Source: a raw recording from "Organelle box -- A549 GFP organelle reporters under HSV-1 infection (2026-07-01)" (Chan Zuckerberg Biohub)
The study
Live A549 human lung adenocarcinoma cells, each well carrying one GFP-tagged organelle marker, are left uninfected or given mCherry-tagged herpes simplex virus 1 (HSV-1) at MOI 3 and imaged by spinning-disk confocal.

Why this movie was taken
It is one of 16 fields of the infected SLC3A2 well; 9 fields of well A3 are the uninfected control. Fields of one well may overlap and are not independent replicates. The field was not chosen for what it shows. Top left: GFP-SLC3A2, a plasma membrane marker (maximum projection, which may not span the cells' whole depth). Top right: label-free phase, reconstructed from brightfield, one plane. Bottom left: the virus's mCherry, which fills infected cells, one plane. Bottom right: Hoechst (DNA), one plane. There are 7 frames, at 0, 3, 6, 9, 12, 15 and 18 h after virus was added; 0.351 µm per pixel. Cells can move, divide or detach unseen between frames. Fluorescence is reduced in size and shown with gamma 0.7 and fixed contrast; the brightest parts can saturate. Bleaching, drift and focus are not corrected.

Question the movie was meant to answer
Do the plasma membrane marker, cell shape, nuclei and viral mCherry signal change over 18 h after virus is added, and if so when and in which cells?

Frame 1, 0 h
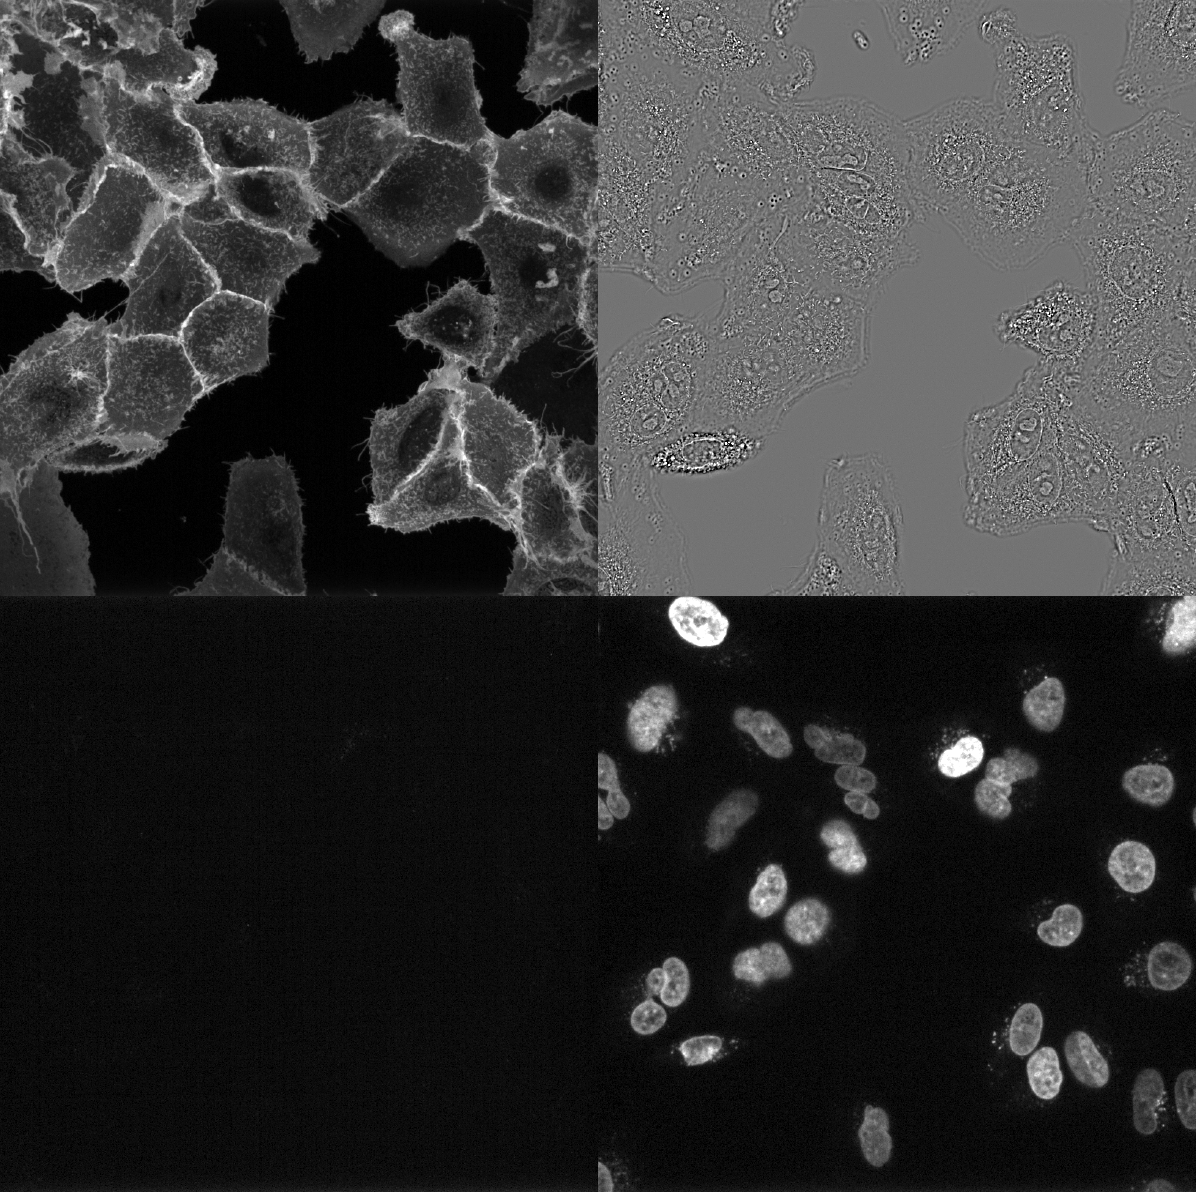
These A549 cells are lung adenocarcinoma epithelium, growing as flat islands with open substrate between them. GFP-SLC3A2 marks the plasma membrane. SLC3A2 (CD98 heavy chain) is a glycoprotein that carries amino acid transporters such as LAT1 to the cell surface and also associates with integrins. HSV-1 is known to fuse with host membranes, send its capsid to the nuclear pore, and transcribe and replicate its DNA in the nucleus. The experiment asks how membrane, cell shape and nuclei change as viral mCherry appears.

At 0 h the cells show no detectable viral expression: mCherry is at background, as expected before viral genes are read, so it cannot yet show which cells virus has entered. SLC3A2 lines cell-cell contacts, where two steep membranes overlap in projection, and extends into fine filopodia or retraction fibres at free edges. Scattered puncta and a few larger patches may be endosomes or membrane folds. Expression varies between cells. Most cells are well spread, with clear nucleoli in phase and textured Hoechst-stained chromatin. Several nuclei are lobed or clustered, and a few stain very brightly, so irregular nuclei precede any viral effect. Two refractile cells, a narrow one beside the lower-left island and a small triangular one at right, already look contracted. Uninfected wells also hold an occasional contracted or blebbing cell, so these two were probably stressed independently of infection.

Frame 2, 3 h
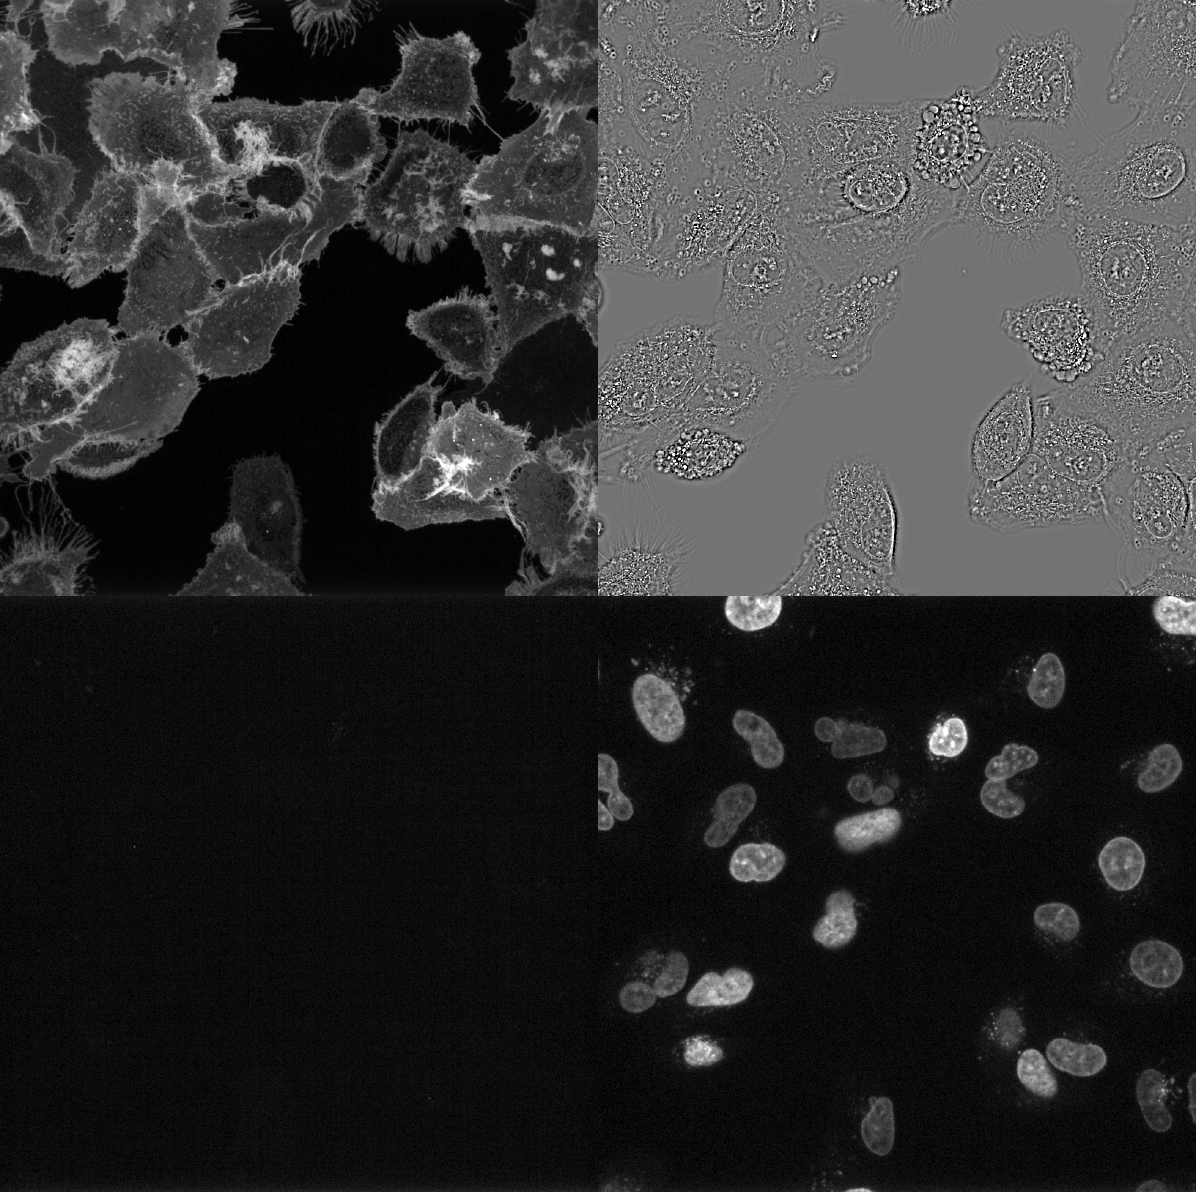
The cells are loosening their contacts and pulling in their edges before viral mCherry rises clearly above background; at most a trace, near the noise, fills one lower-centre cell. The SLC3A2-lined junctions of the upper-left and central islands have largely broken up: gaps open between neighbours, and many free margins bristle with fibres, probably retraction fibres left as the edge withdrew. SLC3A2 also gathers into bright folded patches over several cells, consistent with ruffled or overlapping membrane, though endocytosed marker is possible.

A cell between the two upper islands has rounded and blebs in phase; its nucleus, already very bright at 0 h, is smaller and clumped but not fragmented. The two cells contracted at 0 h, at lower left and right, now bleb too, suggesting cortical contraction or early death in these three. Other nuclei mostly move and change shape. Their Hoechst signal falls by about a third, a drop not seen in the uninfected fields, but chromatin is not yet redistributed and a focus change could contribute.

Cells in the uninfected well, imaged on the same schedule, keep their junctions and spread further over these 3 h, so light exposure alone is an unlikely cause. Infected cells are known to round up, and viral proteins act at focal adhesions (PMC5215335), so an early effect of virus fits, although a well-specific disturbance cannot be excluded from one control well.

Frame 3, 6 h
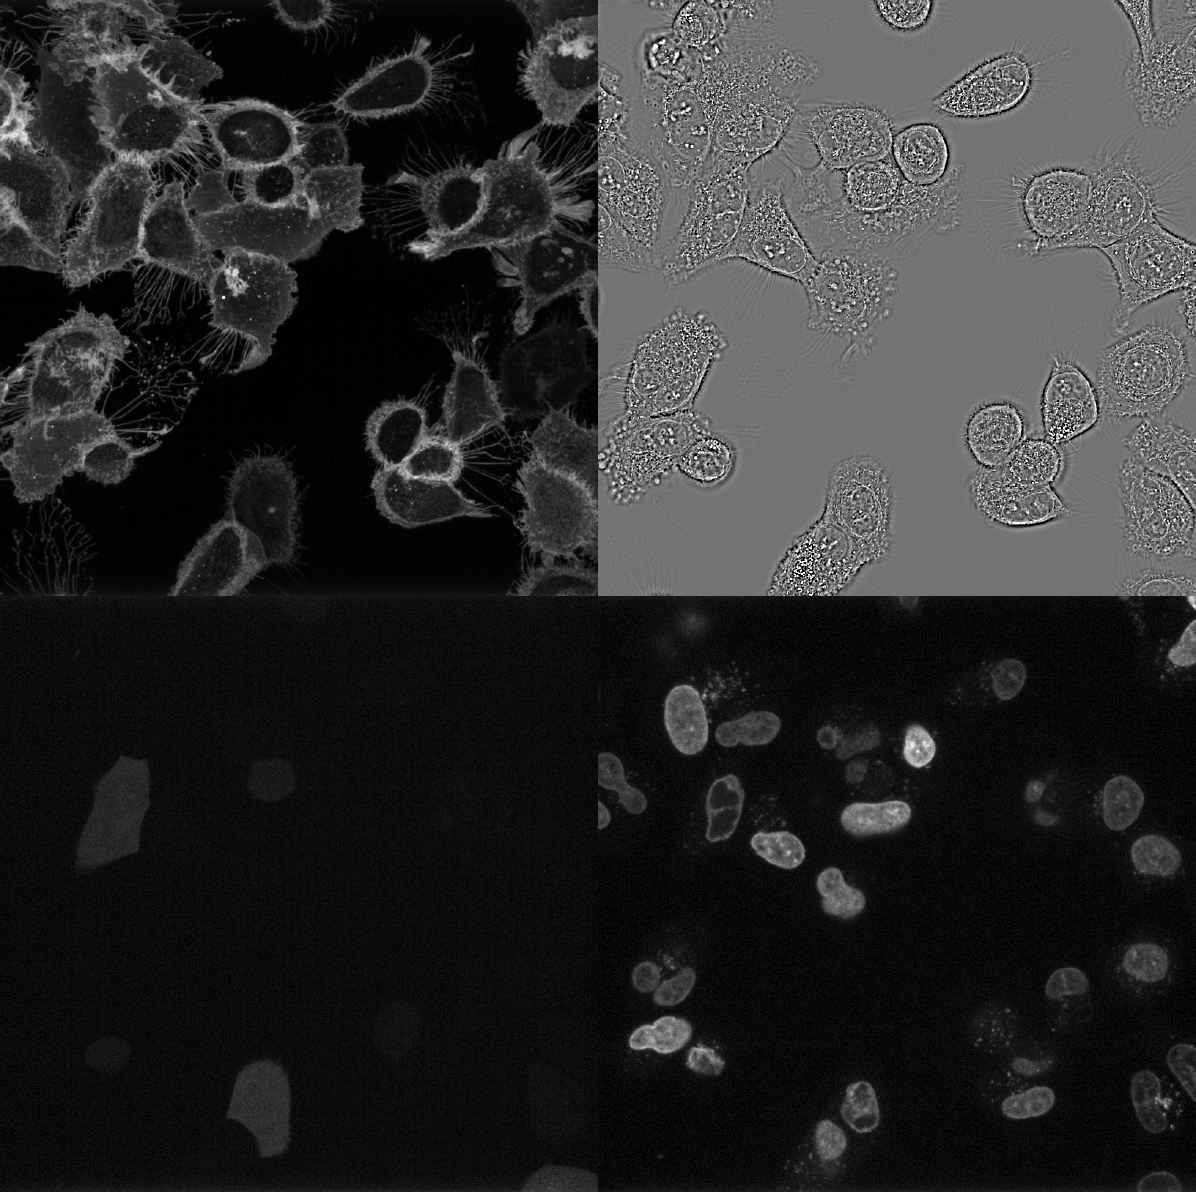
HSV-1 gene expression is now clearly detectable, and nuclear remodelling accompanies it. mCherry fills two whole cells clearly, one in the upper-left island and one at the lower centre, plus a third cut off by the lower-right field edge, and several others faintly. In the two whole bright cells Hoechst is pushed to the nuclear rim and thin internal strands, leaving dark spaces. The upper-left nucleus was evenly stained at 3 h. This fits viral replication compartments displacing host chromatin, as described for HSV-1 (PMC6832731), though no viral DNA is marked here.

Most of the retraction happens in this interval: SLC3A2-marked cells and fibres cover about 66% of the field at 3 h and 50% now, while uninfected cells keep spreading. More cells have contracted into spindles or smooth spheres. SLC3A2 outlines their cortex and long retraction fibres, some left on substrate the cell has vacated. Several rounded cells have little or no mCherry, while the bright lower-centre cell stays spread, so rounding does not track reporter level. Viral effects before reporter accumulation are the likelier explanation, since uninfected cells do not do this.

The blebbing cells are now smooth, two of them round and the right-hand one ovoid, with nuclei still present, which favours transient cortical contraction over early death. Dimmer Hoechst in rounded cells may be nuclei lifting out of focus.

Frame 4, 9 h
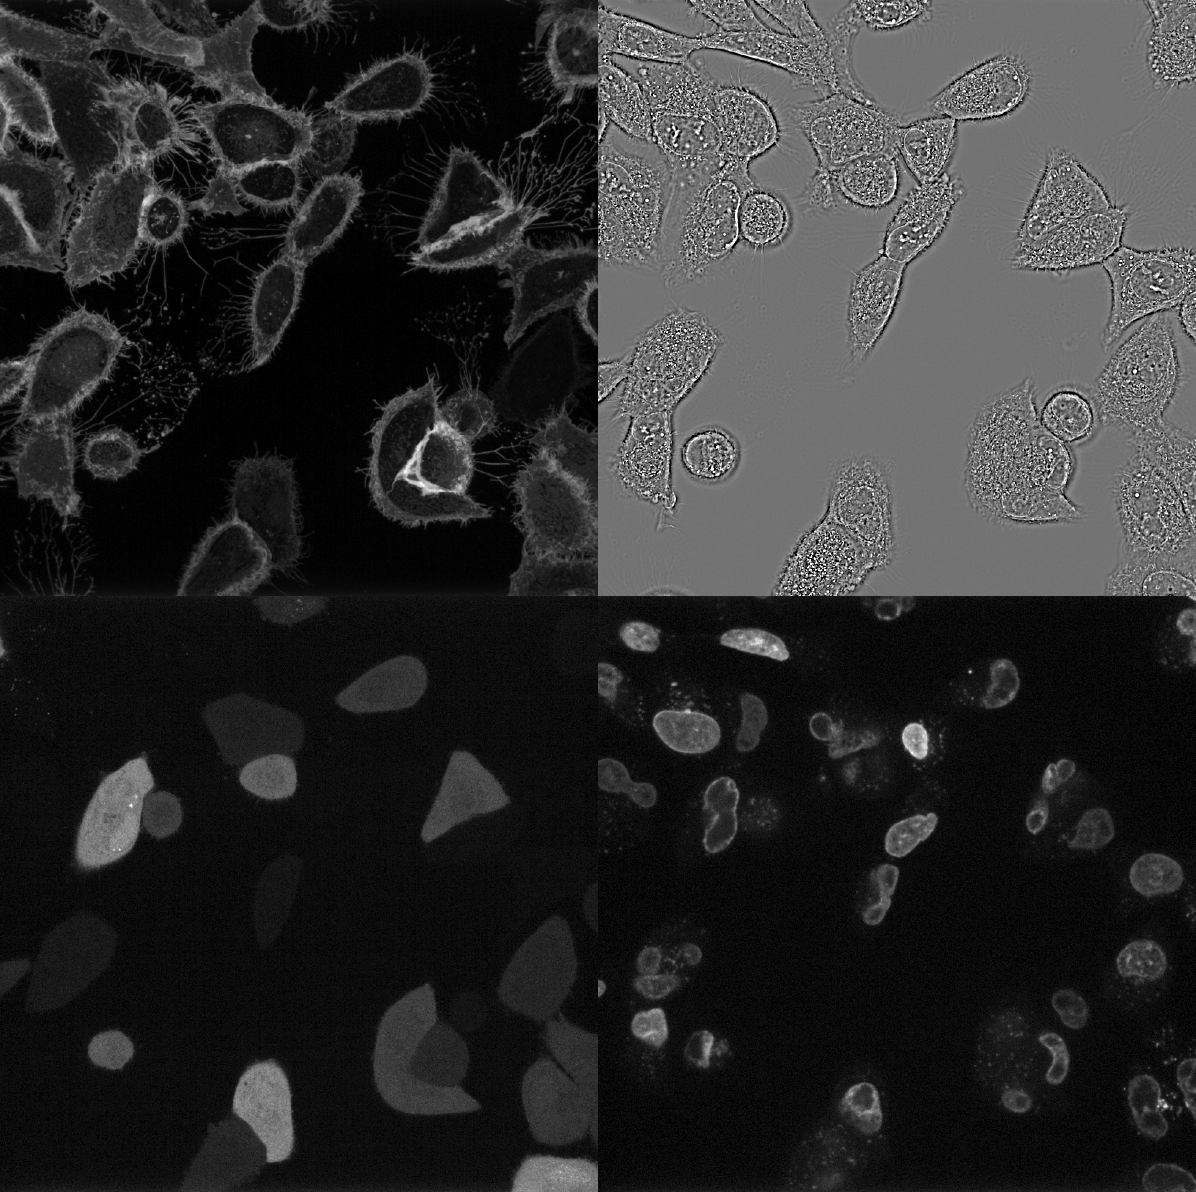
Viral gene expression has spread from a few cells to roughly half the area the cells cover, unevenly. The two cells that led at 6 h are brighter, and many others are newly positive, with the level often changing sharply across a contact. Staggered entry or differing genome dose could explain this.

Several cells that had contracted with little or no mCherry, including the upper spindle and the lower-left round cell, are now positive, supporting contraction before reporter accumulation. The central round cell with the very bright nucleus has partly respread without detectable mCherry, so rounding can reverse; a silent reporter does not show that this cell escaped infection.

Chromatin displacement deepens: the upper-left leader keeps only a thin Hoechst rim, and the lower-left round cell has a bar beside a dark space, consistent with growing replication compartments. The large upper-left nucleus without mCherry stays evenly stained.

At lower right, two contracted cells that flanked a third at 6 h, only the upper one faintly positive, have probably fused. They now form one crescent with even mCherry throughout and no SLC3A2 line across it. The crescent wraps the third cell, which carries about half its mCherry level and is walled off by concentrated SLC3A2. Loss of one cell with respreading of the other remains possible, because a second nucleus is not clearly in the imaged plane.

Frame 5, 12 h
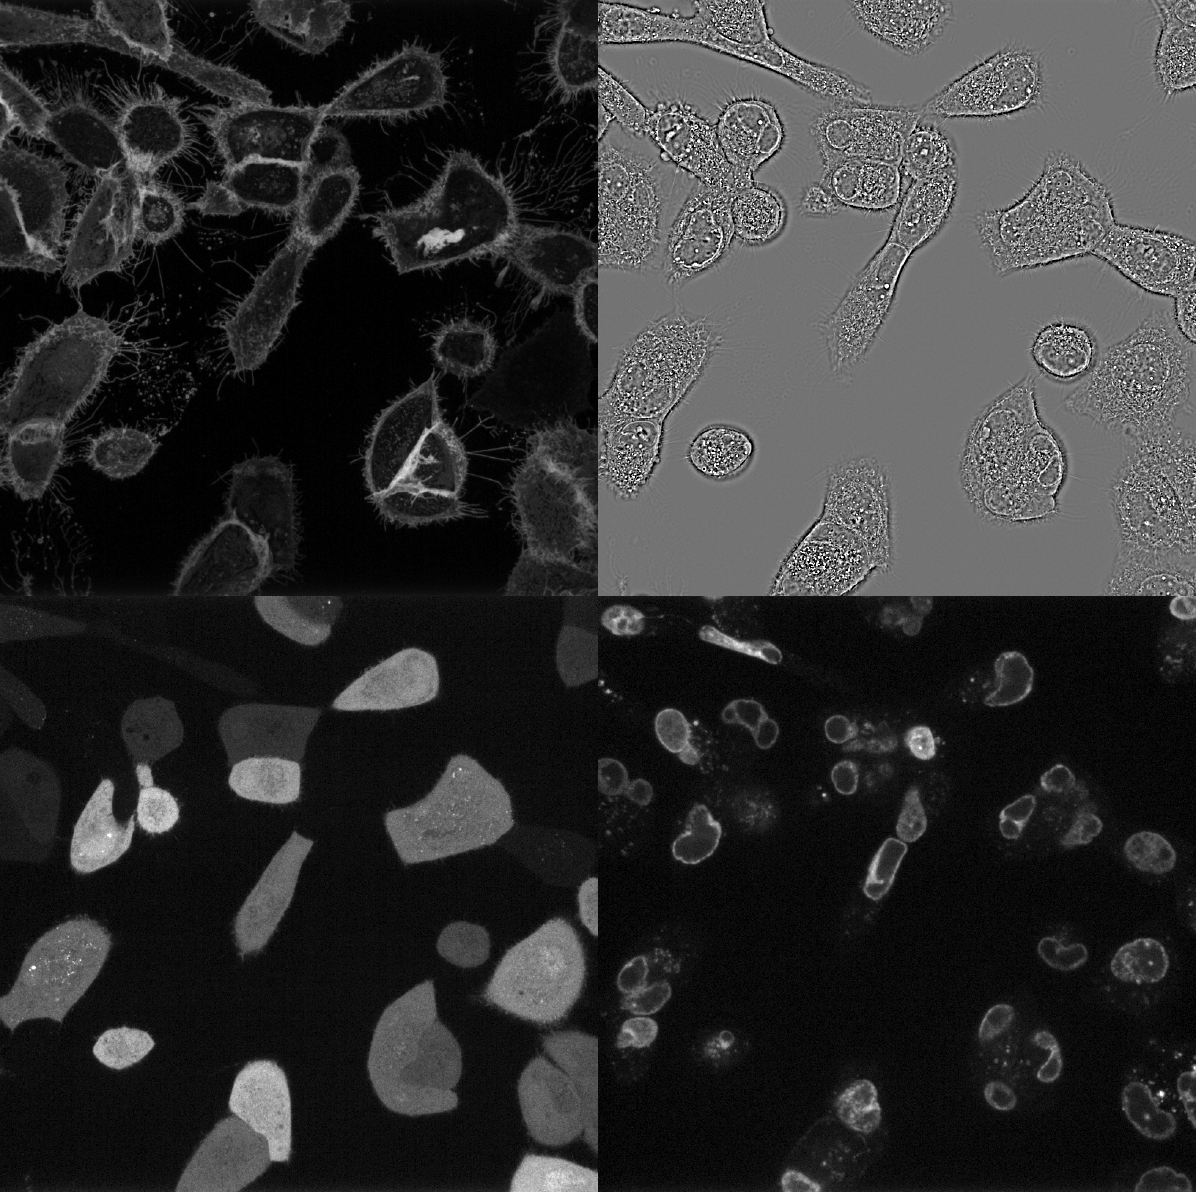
Infected cells are very probably fusing. At right, two cells separated at 9 h by a bright SLC3A2-lined contact, only one with clear mCherry, have become one outline. mCherry runs evenly through it, several nuclei lie inside, and the contact has collapsed into a compact SLC3A2 patch. The mCherry-filled area has doubled, as expected if the partner's cytoplasm joined it. Its mean level also doubled, so synthesis outpaced any dilution. HSV-1 gB, gD and gH/gL are known to drive cell fusion (PMC5334651). The lower-right crescent now shows two nuclei, supporting fusion there too. Its wrapped neighbour has risen from about half to about four fifths of the crescent's mCherry level, but a step and internal membranes remain, so the two cytoplasms have not fully mixed.

Viral expression is climbing in most positive cells and appearing in more. The round cell beside the upper-left leader has risen about sixfold and caught up, while the leader's rise is slowing, to about one and a half times its 9 h level. Chromatin displacement follows: the lower spindle's nucleus is now a hollow rim.

The large upper-left cell without mCherry has contracted and blebs, its nucleus shrunken, again before detectable reporter. The central very bright nucleus's cell remains negative.

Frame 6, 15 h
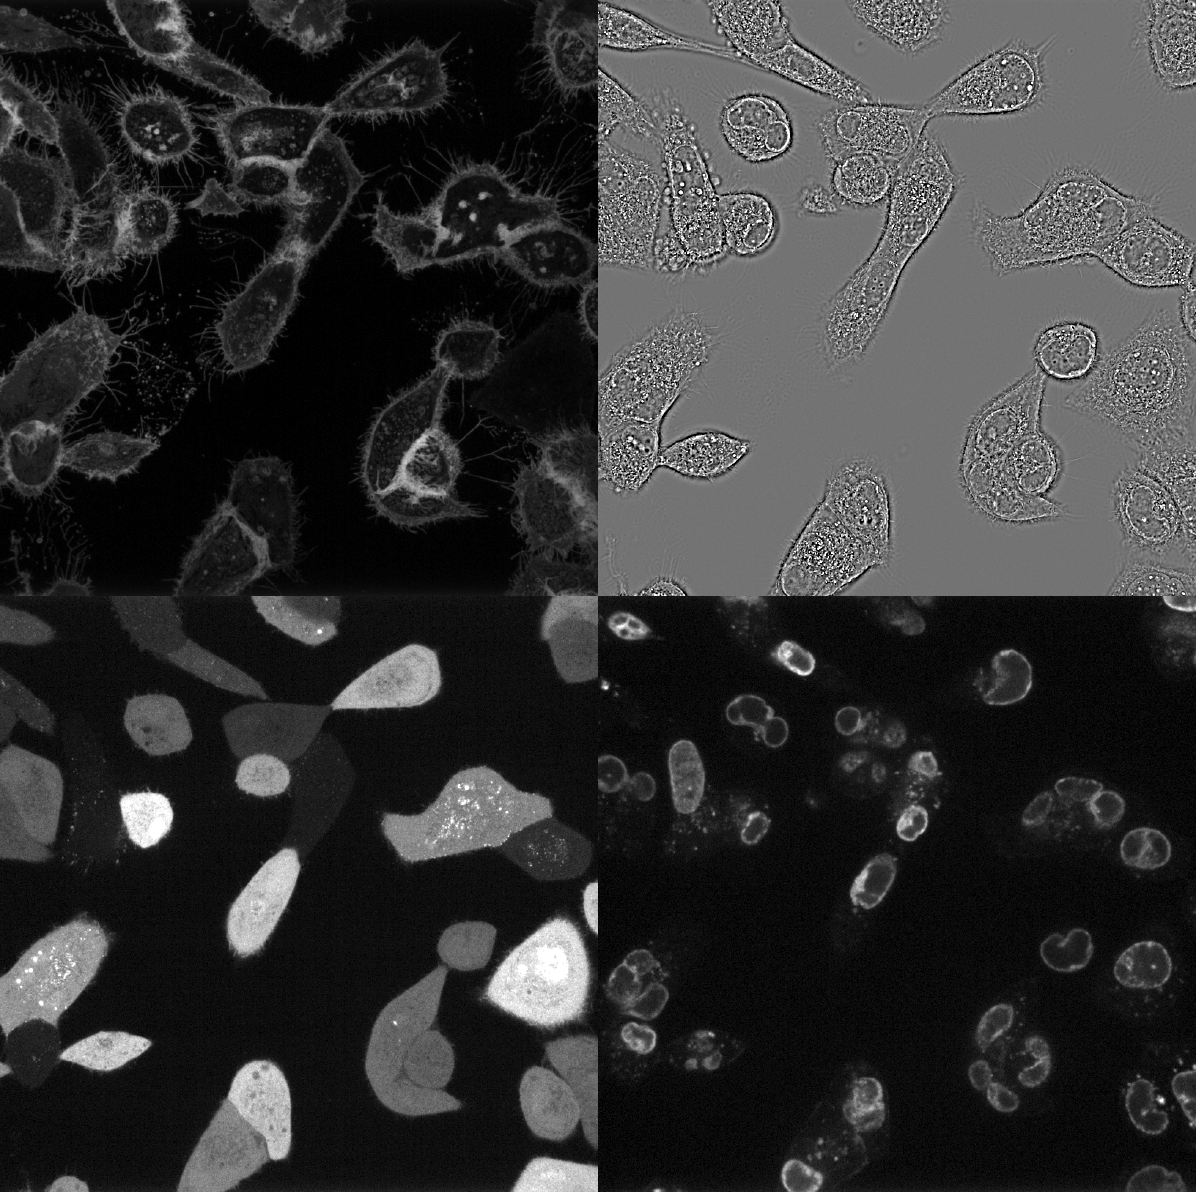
Infection is still advancing, and the fused cell at right is reorganising its contents. Its nuclei have gathered into a cluster, its compact SLC3A2 patch has broken into rounded internal spots, and many bright mCherry puncta have appeared. The remnant contact membrane is probably being internalised; the mCherry puncta could be lysosomes or aggregates. The central very-bright-nucleus cell and its lower neighbour now share one outline with two nuclei and no clear SLC3A2 partition, so they may have fused too, at faint mCherry.

Viral expression is rising fastest in the large right-hand cell with little SLC3A2, where mCherry is strongest over the nucleus, and in the lower spindle. The upper elongated cells have turned clearly positive.

The upper-left leader and its hollow nucleus are missing from the imaged plane. The cell detached, lifted out of that plane, or merged with its round partner, now larger and brighter. The blebbing cell beside it has elongated into the vacated space, its nucleus again large and evenly stained, so the shrinkage at 12 h was reversible. A trace of diffuse mCherry, with scattered brighter puncta, now fills this cell, so viral expression may be starting there. The lower-right crescent keeps its mCherry step, with the wrapped cell still at about three quarters of its level.

